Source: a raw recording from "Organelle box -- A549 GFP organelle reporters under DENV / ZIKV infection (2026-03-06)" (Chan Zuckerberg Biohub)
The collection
Live A549 human lung adenocarcinoma cells, each well carrying one GFP-tagged organelle marker, were imaged in 3D every 6 h on a spinning-disk confocal, in two uninfected wells, one Dengue-infected and one Zika-infected condition. It allows organelles and cell shape to be compared with and without virus. Nobody chose this field for what it shows, and it may be uneventful.
This movie: an uninfected control field, well A1. Left: GFP-tagged MAP4, a marker for microtubules, as the archive's maximum projection, which may not span the cells' whole depth. Right: label-free phase of the same field, one plane, reconstructed from brightfield. Scale 0.353 µm per pixel. Only 4 frames, at 0, 6, 12 and 18 h after the first; filming began a few hours after virus was added to the infected wells. Cells can move, divide or detach unseen between frames. Fluorescence is reduced in size, with gamma 0.7 and fixed contrast; the brightest parts can saturate. Bleaching, drift and focus were not further corrected. There is no nuclear or membrane channel. Fields of one well may overlap and are not independent replicates.

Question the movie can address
What do the MAP4-GFP signal, cell shape and cell coverage look like in uninfected cells at each time point, and does anything differ between them?

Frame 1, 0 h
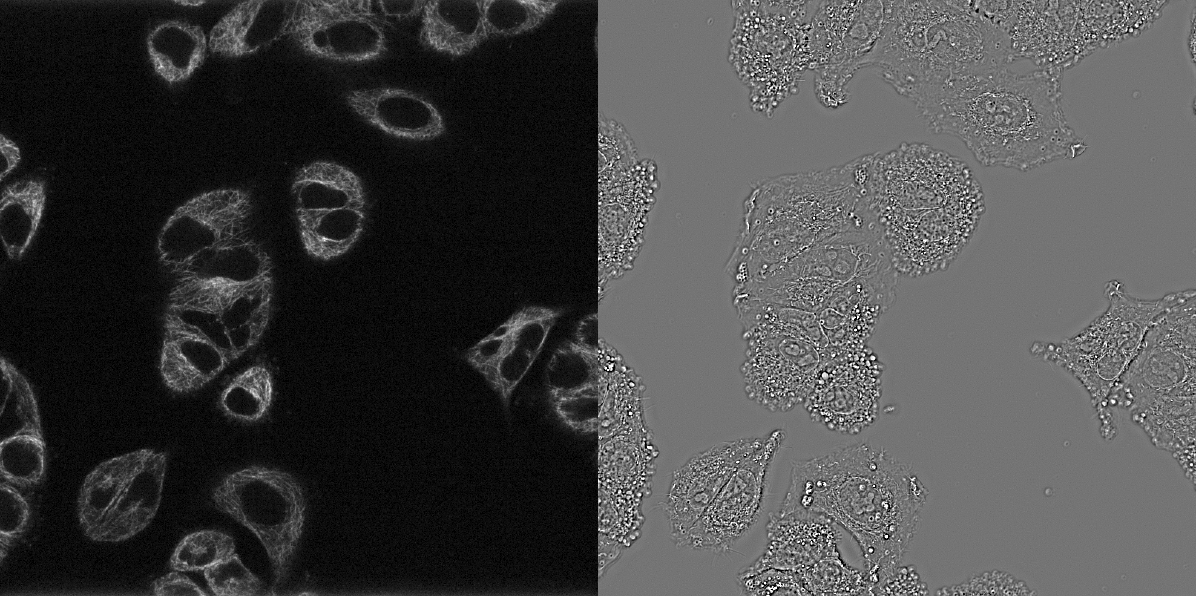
These A549 cells, an epithelial line from a human lung tumour, are in interphase and have grown into small islands that cover a little under half of the surface. MAP4 binds along the microtubule wall and favours polymer growth and stability (PMC10232483), so MAP4-GFP reports the tracks on which motors move vesicles and position organelles, and from which cells build spindles to divide. In other work, flaviviruses reorganise the cytoskeleton around perinuclear replication sites; Zika, for instance, gathers microtubules into a cage there (PMC8699624). This uninfected well shows how much the array and the cells change without virus, through growth, division and crowding.

The microtubules form fine, curving meshworks, densest around dark ovals that exclude MAP4 and are almost certainly nuclei. In one cell the captured array is elongated and gathers toward a tapered end, which could suggest polarity, although in phase this cell is broad and its thin margin already meets the upper island. No clear spindle is visible. Two nuclei lie close together with a thin microtubule band between them, probably recent sisters or a binucleate cell; without a membrane marker I can't tell which.

In phase, some cells are flat with broad thin margins while others are compact and edged with round beads, perhaps blebs or vesicles. MAP4 signal fills only about 60% of the area the cells cover in phase, so the projection probably misses or under-represents peripheral microtubules.

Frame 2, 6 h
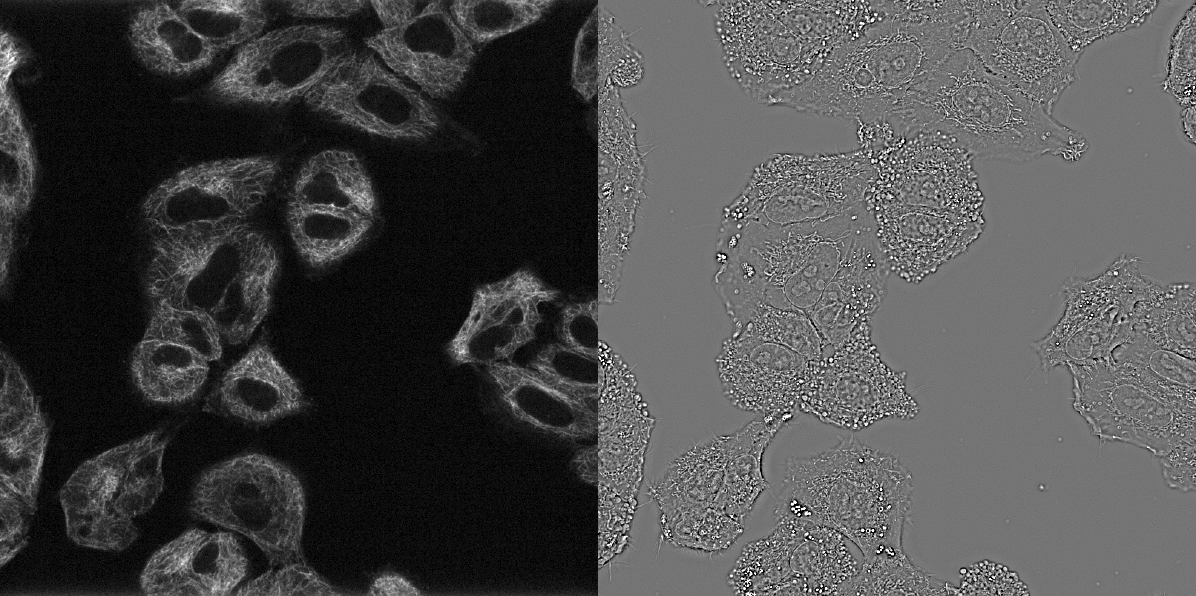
Over these six hours the uninfected cells spread and shift, and their islands begin to join, while the microtubule array stays an interphase meshwork around each nucleus. Cells now cover about 52% of the surface, up from about 44%. In the upper island, a cell with a small round MAP4-free body beside its nucleus has moved that nucleus roughly 20 µm to lie beside the cell with the elongated array. That second cell was already in contact at its thin margin; its own nucleus has shifted only about 5 µm toward its array-rich end, while a tail stays attached on the opposite side. This is compatible with slow travel that way, but too small a shift to prove polarity.

A compact cell at the lower end of the central island has spread from a rounded to an angular outline. In phase the upper and central islands now touch, and a pointed cell below has reached the central island with its tip, though much bare surface remains.

The paired nuclei now each have their own array, with two bands and a notch between them. This favours two adjoining cells, possibly sisters, over one binucleate cell.

MAP4 signal now fills about 80% of the cell area and is somewhat brighter. Flattening could contribute, but fields in other wells broaden at the same step while another field of this well shrinks as its cells spread. Imaged depth therefore probably matters, and I would not infer more polymer. No spindle is visible, though a whole mitosis could fit between frames.

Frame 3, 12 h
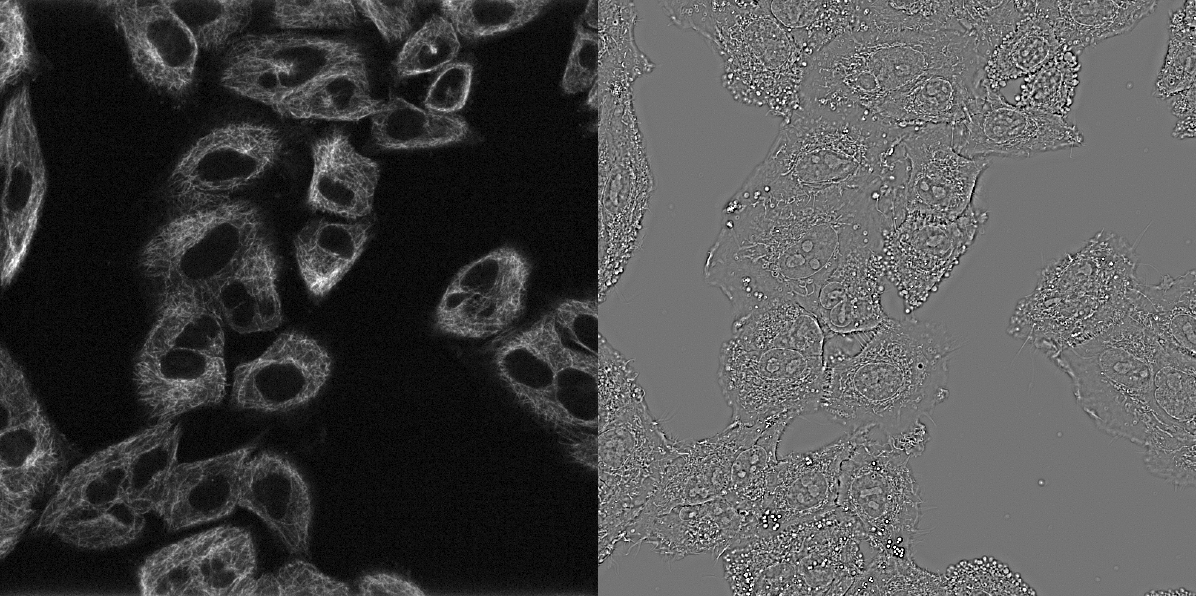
The uninfected cells are still spreading and rearranging, now covering about 60% of the surface, and their number has probably grown by division at several sites. Near the lower island, one large cell with a nuclear area of roughly 230 µm² has given way to two side-by-side cells of about 140 and 150 µm². In the upper island, the cell with the tail is replaced by two smaller cells that meet at a tapered MAP4 tip, and a large neighbour by two compact, bead-edged cells with only a thin rim of microtubules around the nucleus. The MAP4-free nuclear areas there are also smaller than before. Large cells replaced in place by smaller pairs favour division, but no spindle or midbody is clear, so unseen mitoses are my inference; migration from neighbouring areas could also add cells.

The close pair is now plainly two cells, settling the binucleate question. Each has its densest microtubules at the end away from its partner and its nucleus nearer the shared border, which suggests opposite polarity. They still touch in phase despite the gap in MAP4.

The angular cell at the lower end of the central island has spread a broad, thin margin beyond its MAP4 array. The lower island has met neighbouring cells on its other side, and together with the central island they now enclose a small bare patch, but open surface remains. The interphase meshwork persists throughout, so this much reshaping needs no virus.

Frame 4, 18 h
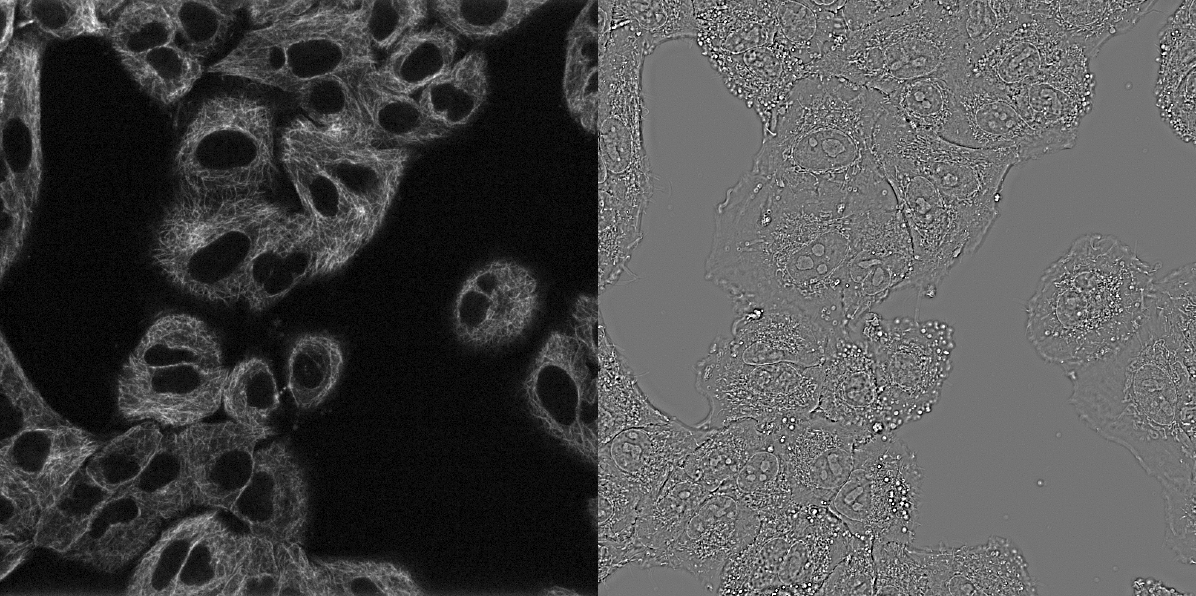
At least one of these uninfected cells has now divided. The broad angular cell below the central island has been replaced by two smaller cells joined by a thin, beaded MAP4 strand, most likely the intercellular bridge of late cytokinesis, where leftover spindle microtubules persist until the daughters separate. Each daughter has already rebuilt an interphase array, a narrow rim around its nucleus, and the parent's thin margin is gone, as expected if it rounded up for mitosis. The spindle itself formed unseen between frames. The similar thin-rimmed cells near the upper island at 12 h were therefore probably new daughters too; cells there now have fuller arrays.

The former end-to-end pair probably slid past one another: their nuclei lie side by side, and their arrays run alongside each other and meet the central island, so the opposed polarity did not last. The small bare patch has closed, though open surface remains. Through growth and crowding alone, the meshwork is remodelled but not lost.

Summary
These uninfected A549 cells kept an interphase microtubule meshwork while they spread, moved and multiplied. MAP4 binds microtubules, which carry organelles in interphase and are rebuilt into a spindle for division. At 0 h the cells formed islands over a little under half of the surface, and meshworks surrounded MAP4-free nuclei. By 6 h several cells had spread and islands had begun to touch. At 12 h the close pair was plainly two cells with oppositely placed arrays, and three large cells, two in the upper island and one near the lower, had each been replaced in place by two smaller ones, probably daughters. By 18 h the broad cell at the lower end of the central island had been replaced by two smaller cells joined by a beaded MAP4 strand, most likely an intercellular bridge. Both already had interphase arrays. The former pair lay side by side, so its polarity had not lasted. Spindle assembly and breakdown happened unseen between frames. The system is therefore a growing, motile epithelial population whose microtubules are remodelled repeatedly without being lost.

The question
The movie answers it partly. All four frames show perinuclear MAP4 meshworks and no wholesale collapse of the array. Cell coverage rises steadily, about 44, 52, 60 and 64% of the field at 0, 6, 12 and 18 h, and three other uninfected fields also fill in. Shape changes too: compact, bead-edged cells are common at 0 h, and broader cells and joined islands are clearer later, although open surface remains at 18 h. MAP4 signal fills about 62% of the cell area at 0 h and 80 to 85% afterwards, and is somewhat brighter. Imaged depth prevents a reading of polymer amount: in another field of this same well the MAP4 area shrinks while the cells spread. Division is best supported by comparing 12 and 18 h, where a probable bridge is visible, and is likely at three sites between 6 and 12 h. One field cannot set a normal range or show any effect of virus.

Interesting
1. Edge beads seem to disappear as cells spread. The cell at the lower end of the central island is beaded at 0 and 6 h, largely smooth when broad at 12 h, and its presumed daughters are beaded again at 18 h. The close pair is likewise beaded at 0 and 6 h and largely smooth when spread at 18 h. Beads may be blebs holding spare membrane. Confidence is moderate for the pattern and low for the cause; a membrane dye and minute-scale imaging, with and without myosin inhibition, would test it.

2. Several cells contain more than one MAP4-free area. One cell in the upper island keeps a small round void beside its nucleus in all four frames, and phase shows a nucleus-like rim around it, so a micronucleus or small second nucleus is more likely than a passing vacuole. The right-hand cell whose array stands apart at 18 h, though its thin margin still touches neighbours, has a similar smaller void. Identity is uncertain; DNA and membrane dyes with full z-stacks would decide.

3. One thin-rimmed cell near the upper island has a bright MAP4 spot within its dark central area at 12 h. It could be a centrosomal focus, a midbody remnant or microtubules overlying the nucleus. A neighbour with a full interphase array has a bright, less compact focus at its nuclear edge, which makes a centrosomal focus somewhat more likely. Confidence is low; z-sections with pericentrin and CEP55 labels would separate these.

